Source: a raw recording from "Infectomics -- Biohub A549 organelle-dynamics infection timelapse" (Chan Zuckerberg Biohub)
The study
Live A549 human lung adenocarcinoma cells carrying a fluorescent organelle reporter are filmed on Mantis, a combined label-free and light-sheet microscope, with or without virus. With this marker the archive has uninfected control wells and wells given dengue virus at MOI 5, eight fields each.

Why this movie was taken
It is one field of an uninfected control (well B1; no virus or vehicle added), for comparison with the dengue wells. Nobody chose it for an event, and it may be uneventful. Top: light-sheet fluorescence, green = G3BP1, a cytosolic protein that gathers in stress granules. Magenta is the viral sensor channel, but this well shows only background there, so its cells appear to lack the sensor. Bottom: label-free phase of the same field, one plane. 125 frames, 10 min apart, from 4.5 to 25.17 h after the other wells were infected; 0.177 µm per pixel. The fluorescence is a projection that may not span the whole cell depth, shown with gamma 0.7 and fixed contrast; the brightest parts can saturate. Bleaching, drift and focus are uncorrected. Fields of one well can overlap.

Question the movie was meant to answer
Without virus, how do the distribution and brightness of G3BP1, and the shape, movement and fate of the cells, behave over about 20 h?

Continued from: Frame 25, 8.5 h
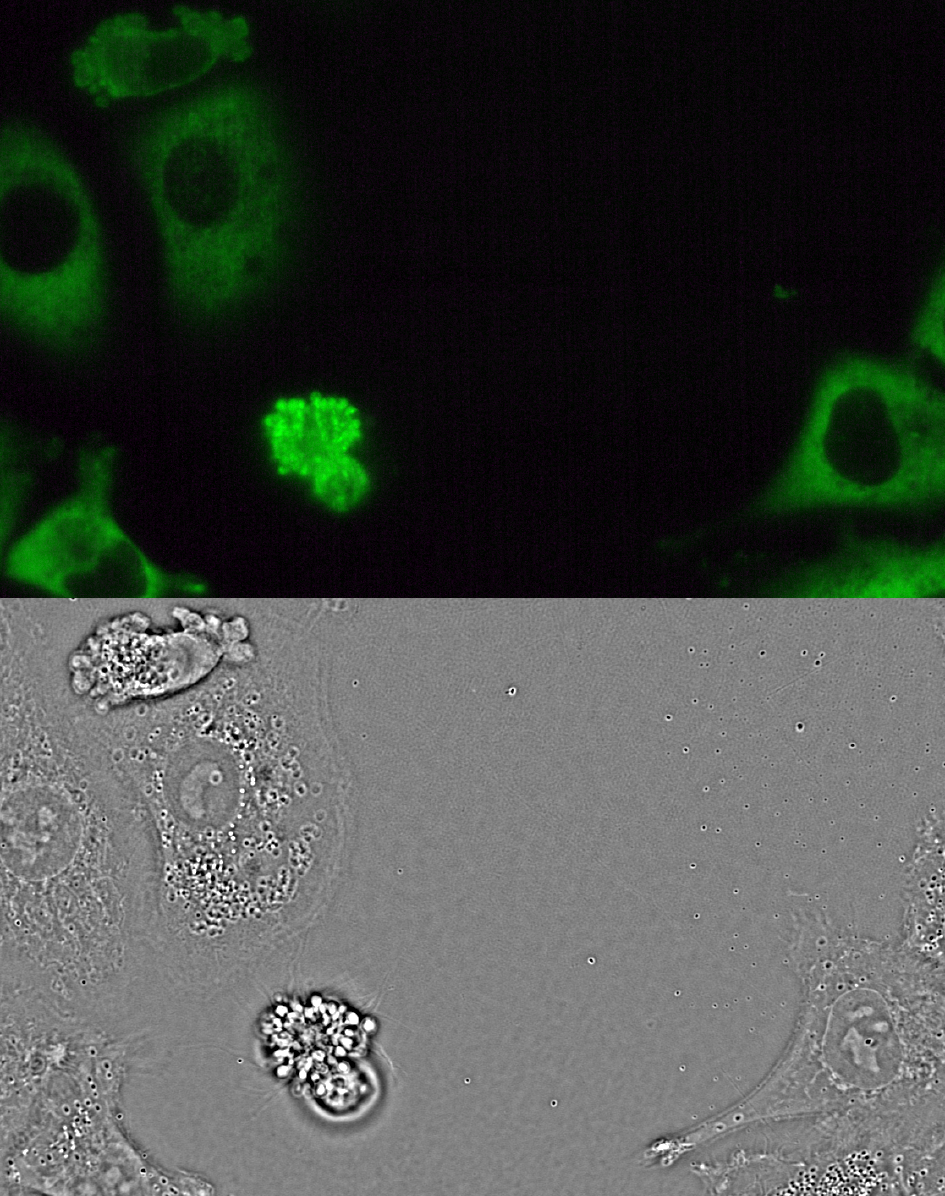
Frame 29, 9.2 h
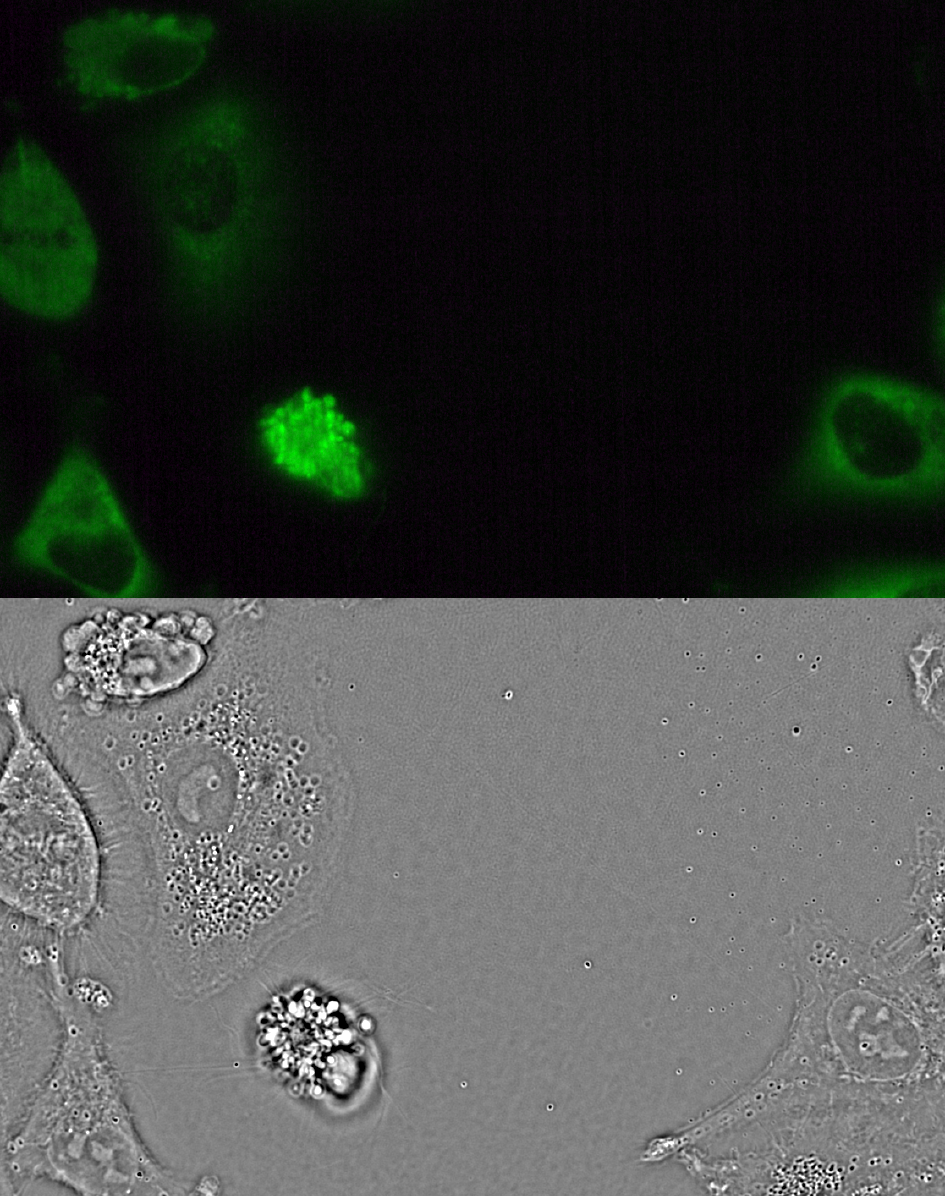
The cell at the left edge enters mitosis. At 9.0 h its nucleus still excludes G3BP1, but its outline and nucleoli can no longer be made out in phase, consistent with prophase. By 9.2 h G3BP1 has flooded the former nuclear space, so the nuclear envelope has broken down within about 10 minutes. The irregular band that remains dark across the middle is probably condensed chromosomes gathering toward a plate. The cell also rounds, pulling in its margins and leaving a fringe of retraction fibres, which in other cells preserve adhesion and guide respreading. G3BP1 becomes even rather than punctate, so this is mixing of cytosol and nucleoplasm, not stress.

The lower-left cell draws in its side protrusion and lengthens its upward arm, which by 9.2 h ends in a vesicle-rich fork just below the rounding cell, where substrate is being freed; the arm's G3BP1 looks faint only because focus is dim. The rounded cell's bulge persists in phase while G3BP1 fills less of it at 9.0 h, then more at 9.2 h, as expected if the sheet cuts it at different depths. The contracted cell keeps blebbing, but its nucleus with nucleoli is now clear, weakening my early-death reading. The large cell's dimming again resembles focus loss.

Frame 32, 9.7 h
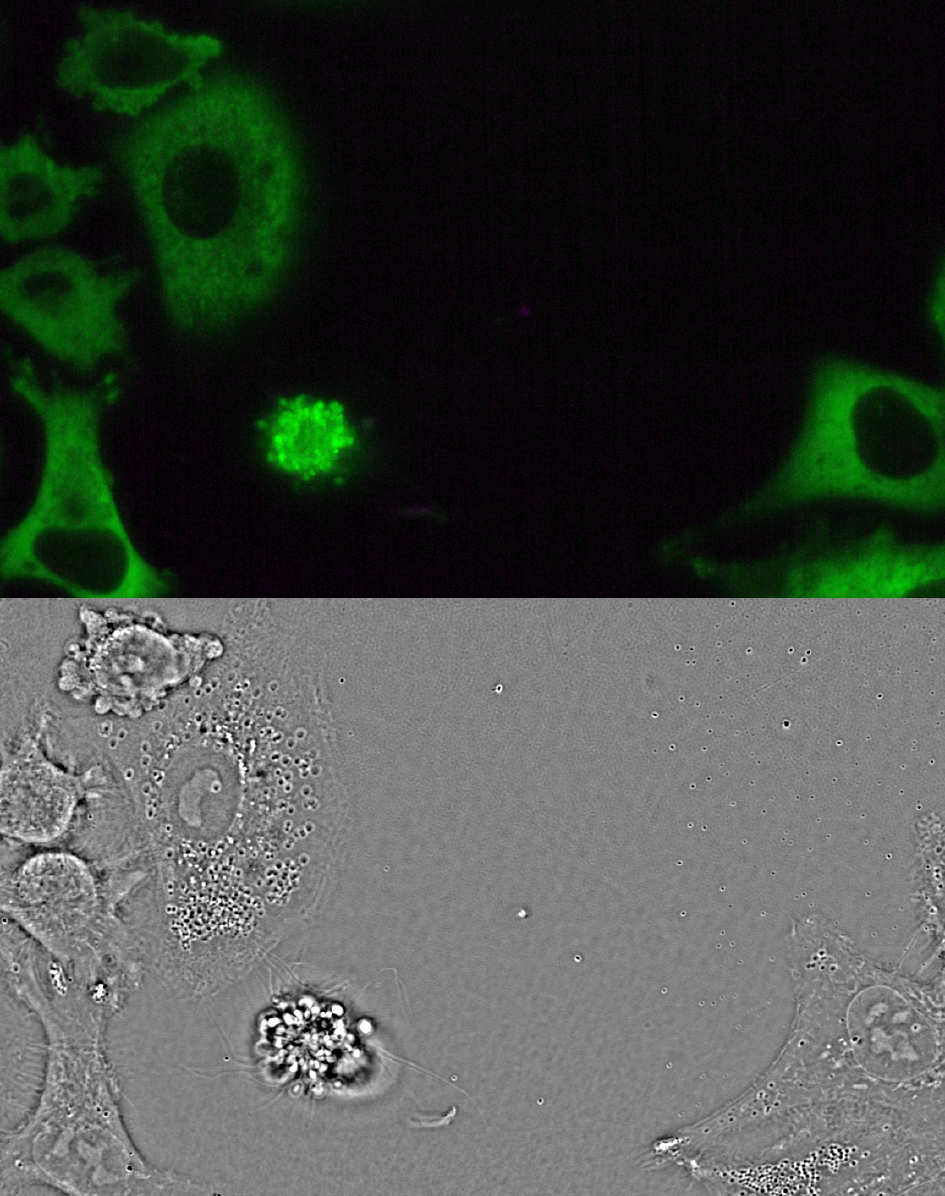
The left-edge cell completes nuclear division and splits its cytoplasm. By 9.3 h two parallel G3BP1-poor bands mark sister chromosome sets separating, so anaphase begins within about 20 minutes of envelope breakdown, suggesting no prolonged spindle-checkpoint arrest. At 9.5 h they lie far apart and the cell elongates and indents between them, as expected from spindle elongation and a contracting actomyosin furrow. By 9.7 h two daughters are separated by a G3BP1-poor gap, each with a dark nuclear region, so envelopes are probably re-forming. Both extend G3BP1-containing protrusions and begin respreading. A thin midbody bridge could remain unseen.

The rounded cell's bulge fills with G3BP1 around dark cavities at 9.5 h, then drops out of fluorescence by 9.7 h, just as the spread cells sharpen. Phase still shows its outline, fainter, so the sheet has probably dropped below it rather than the bulge having retracted or burst.

The lower-left cell's arm persists in phase with its fork against the lower daughter, while its fluorescence alternates with focus. Across the gap, the tapered cell draws its nucleus back from open substrate by about 4 µm in half an hour. Neither daughters nor spread neighbours form obvious stress granules.

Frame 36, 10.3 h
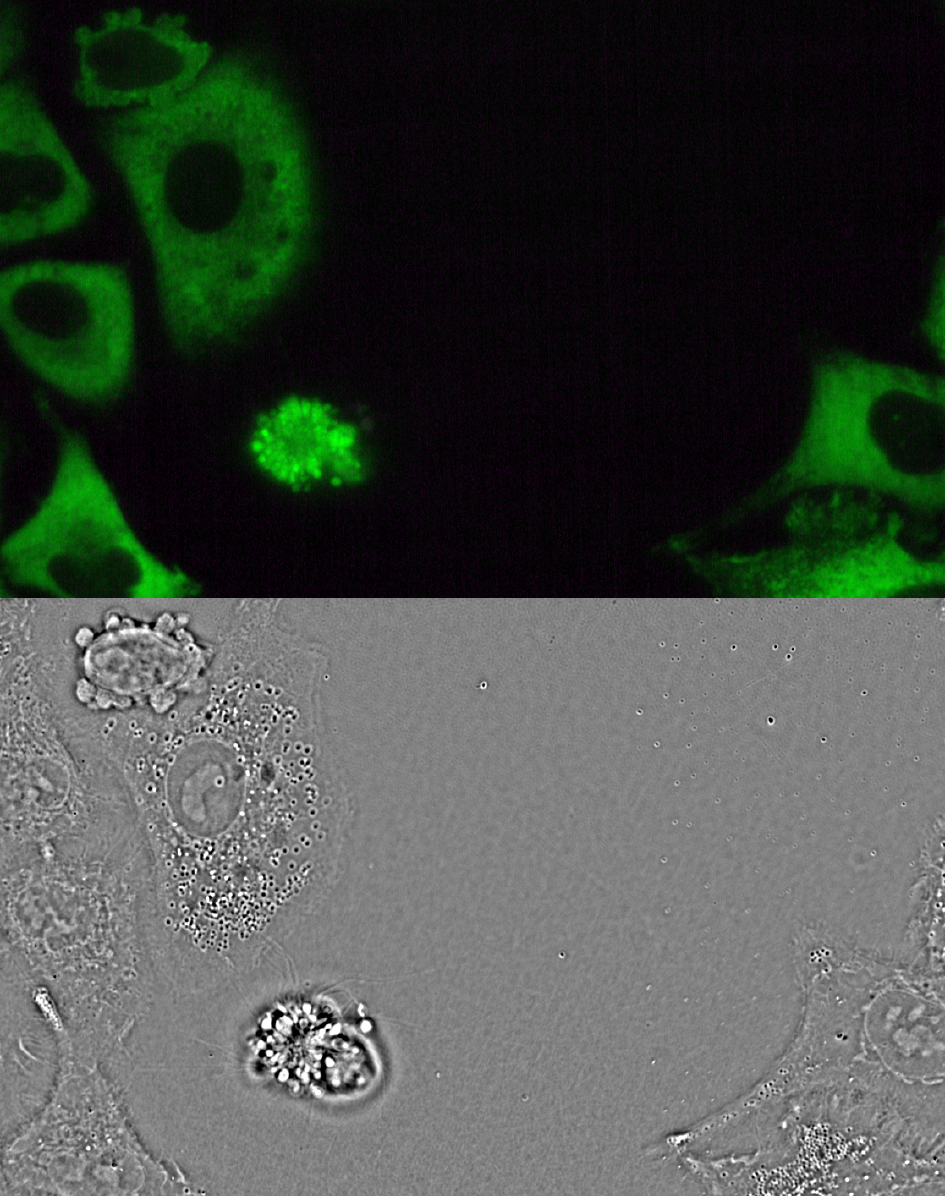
The two daughters are leaving mitosis and returning to interphase shape. Most of their respreading is fast: by 9.8 h their ragged, ruffling edges have smoothed and both have flattened in phase. Their G3BP1-poor nuclei then enlarge through 10.0-10.3 h, as expected when re-formed envelopes import protein and chromatin decondenses, leaving G3BP1 in the cytoplasm. The upper daughter's nucleus remains notched, perhaps a shape left from telophase. A small dense dot in the gap between them could be a midbody, but debris would look similar.

The lower-left cell withdraws its forked arm from beneath the daughters, becoming more triangular. The daughters' respreading may have helped displace it, though this is only a coincidence in time.

The tapered cell is moving its body backward: its nucleus has withdrawn about 7 µm from the gap since 9.2 h while its tip and tail stay out on the substrate, so its ruffles are not pulling the cell forward.

The rounded cell's bulge stands in phase throughout, while its G3BP1 refills by 10.0 h, fades, then returns as lumps, so focus or depth changes explain most of this. The contracted cell becomes a smoother oval but still blebs. No spread cell forms obvious stress granules.

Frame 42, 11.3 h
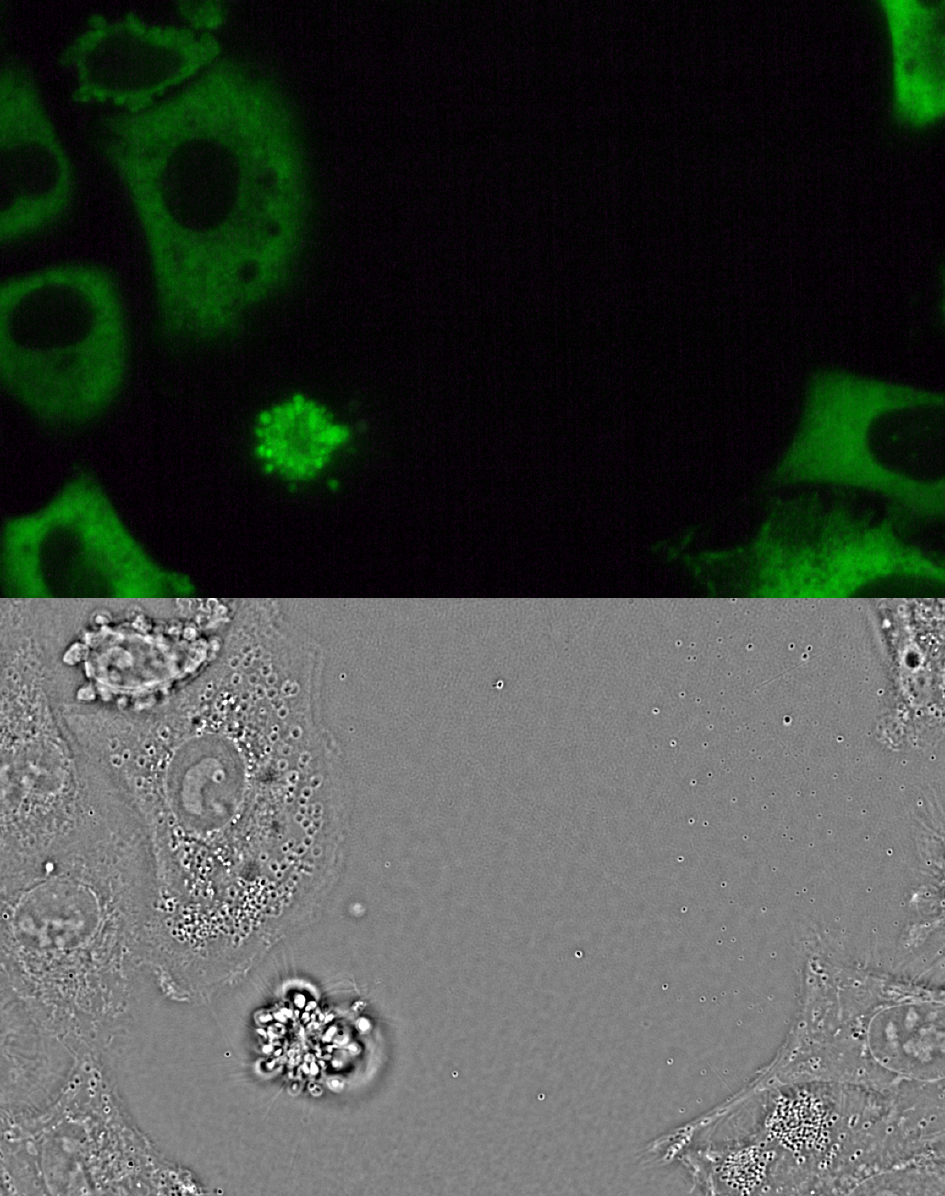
The daughters have largely rebuilt interphase nuclei. The lower one now has a smooth, rounded nucleus that excludes G3BP1 and clear nucleoli in phase, suggesting ribosome production is resuming after mitosis. The dense dot persists between them, modestly supporting a midbody remnant. Below, the lower-left cell retracts its upper arm to a blunt corner, leaving a knobbed tip at 10.7 h as the cytoplasm withdraws.

The tapered cell makes another failed attempt at a front: a ruffled tip at 10.7 h broadens at 10.8 h, narrows by 11.0 h and is gone by 11.2 h. Its nucleus holds its withdrawn position and its tail stays anchored, so protrusion still does not become migration. By contrast, a G3BP1-rich neighbour enters at upper right from about 11.0 h and advances quickly along the open gap.

The rounded cell's bulge loses its G3BP1 by 10.8 h and is reduced in phase to a blurred crescent. The cell's sharp phase outline shrinks by about 15% between 10.3 and 10.8 h, so unlike earlier dips this is probably a real partial retraction or a swing beneath or above the body. The light sheet also sits near the substrate now, since spread cells are crisp, and would miss a raised bulge. The contracted cell keeps blebbing, and a G3BP1-containing lobe appears beside it. No spread cell forms obvious stress granules.

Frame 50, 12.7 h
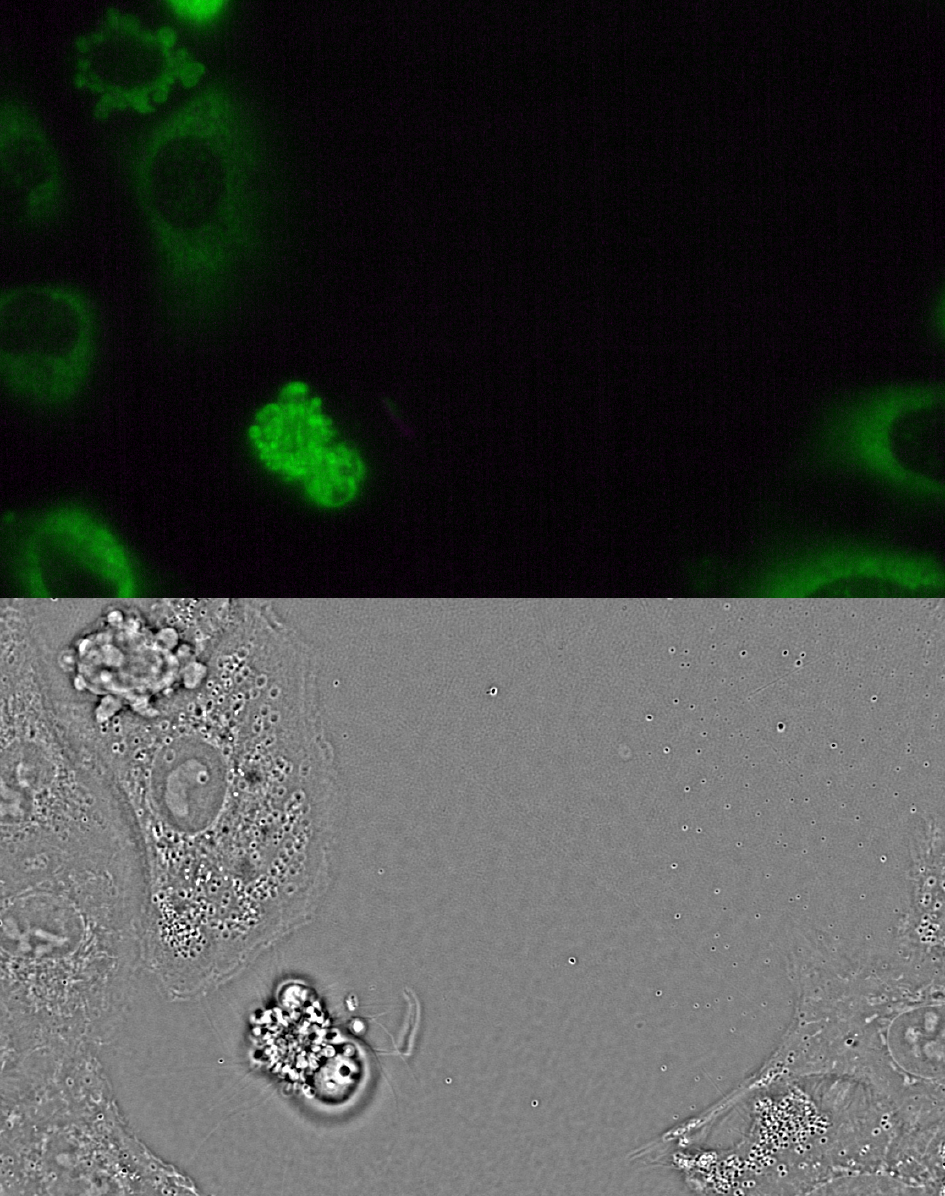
The rounded cell raises clear lobes again: a G3BP1-containing bleb emerges at its upper end by 12.2 h, then a second appears on the opposite side by 12.5 h and swells into a large, vacuole-like lobe by 12.7 h. The second lobe lies where phase had kept a blurred crescent since 11.3 h, and it brightens as the spread cells dim, so the old bulge has probably enlarged or come back into the light sheet rather than formed anew. Contractile pressure is probably lifting membrane from the cortex at weak spots. Because the lobe retains G3BP1, this still looks like a cell that can contain its cytosol, though its fate remains open.

The contracted cell rounds up and carries larger blebs. The fast neighbour at upper right leaves the field by about 12.0 h, so its advance along the gap did not last. The tapered cell lets its nucleus slip a few micrometres farther from the gap.

The dot between the daughters is no longer visible, weakening the midbody idea. At 12.7 h the spread cells' G3BP1 dims and blurs while phase shows them still flat and intact, favouring a light-sheet focal shift over protein loss; no stress granules are evident.

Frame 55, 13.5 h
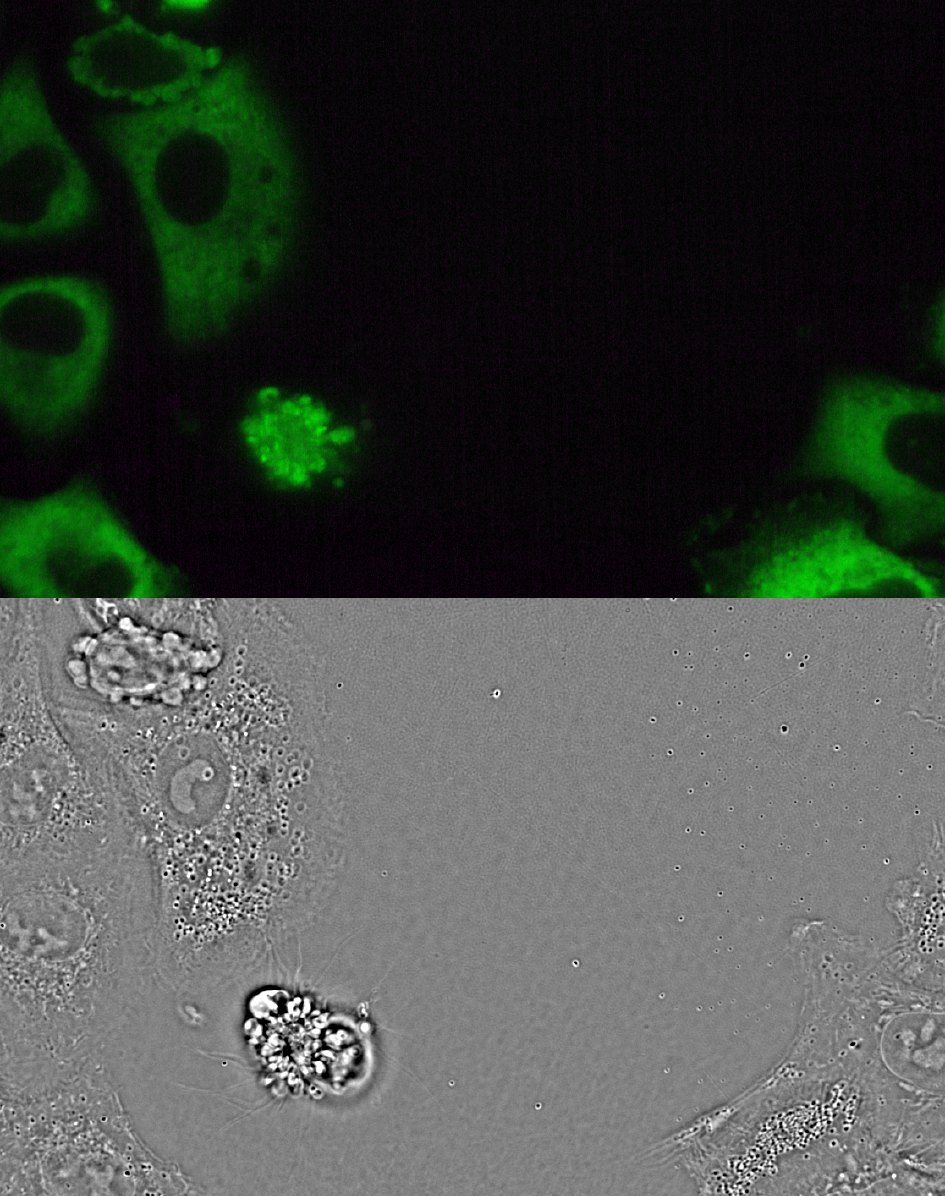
The rounded cell shifts its side lobe round its flank. The lobe stands at the lower side at 12.8 h, is a small cone at 13.0 h, when the cell's phase outline also contracts, and by 13.2 h is a full sphere farther up the side with dark, probably vacuolar cavities. The bleb at the cell's upper end keeps its place meanwhile, so the lobe probably retracts and re-expands, or creeps along the surface, instead of the cell rolling. By 13.5 h the lobe has lost most of its G3BP1 area, leaving scattered knobs, but phase still shows it at full size while spread cells brighten sharply; the light sheet has probably dropped toward the substrate. Fine radiating fibres suggest the cell remains tethered.

The contracted cell becomes a longer oval with smaller peripheral blebs, suggesting its cortex is containing pressure better, although it does not respread.

The spread cells' G3BP1 recovery supports the earlier focus explanation. It remains diffuse without granules; dark voids in the large cell match patches in phase, probably organelles excluding cytosol. The tapered cell extends a flat upper lamella with a small ruffled tip, but its nucleus barely advances.

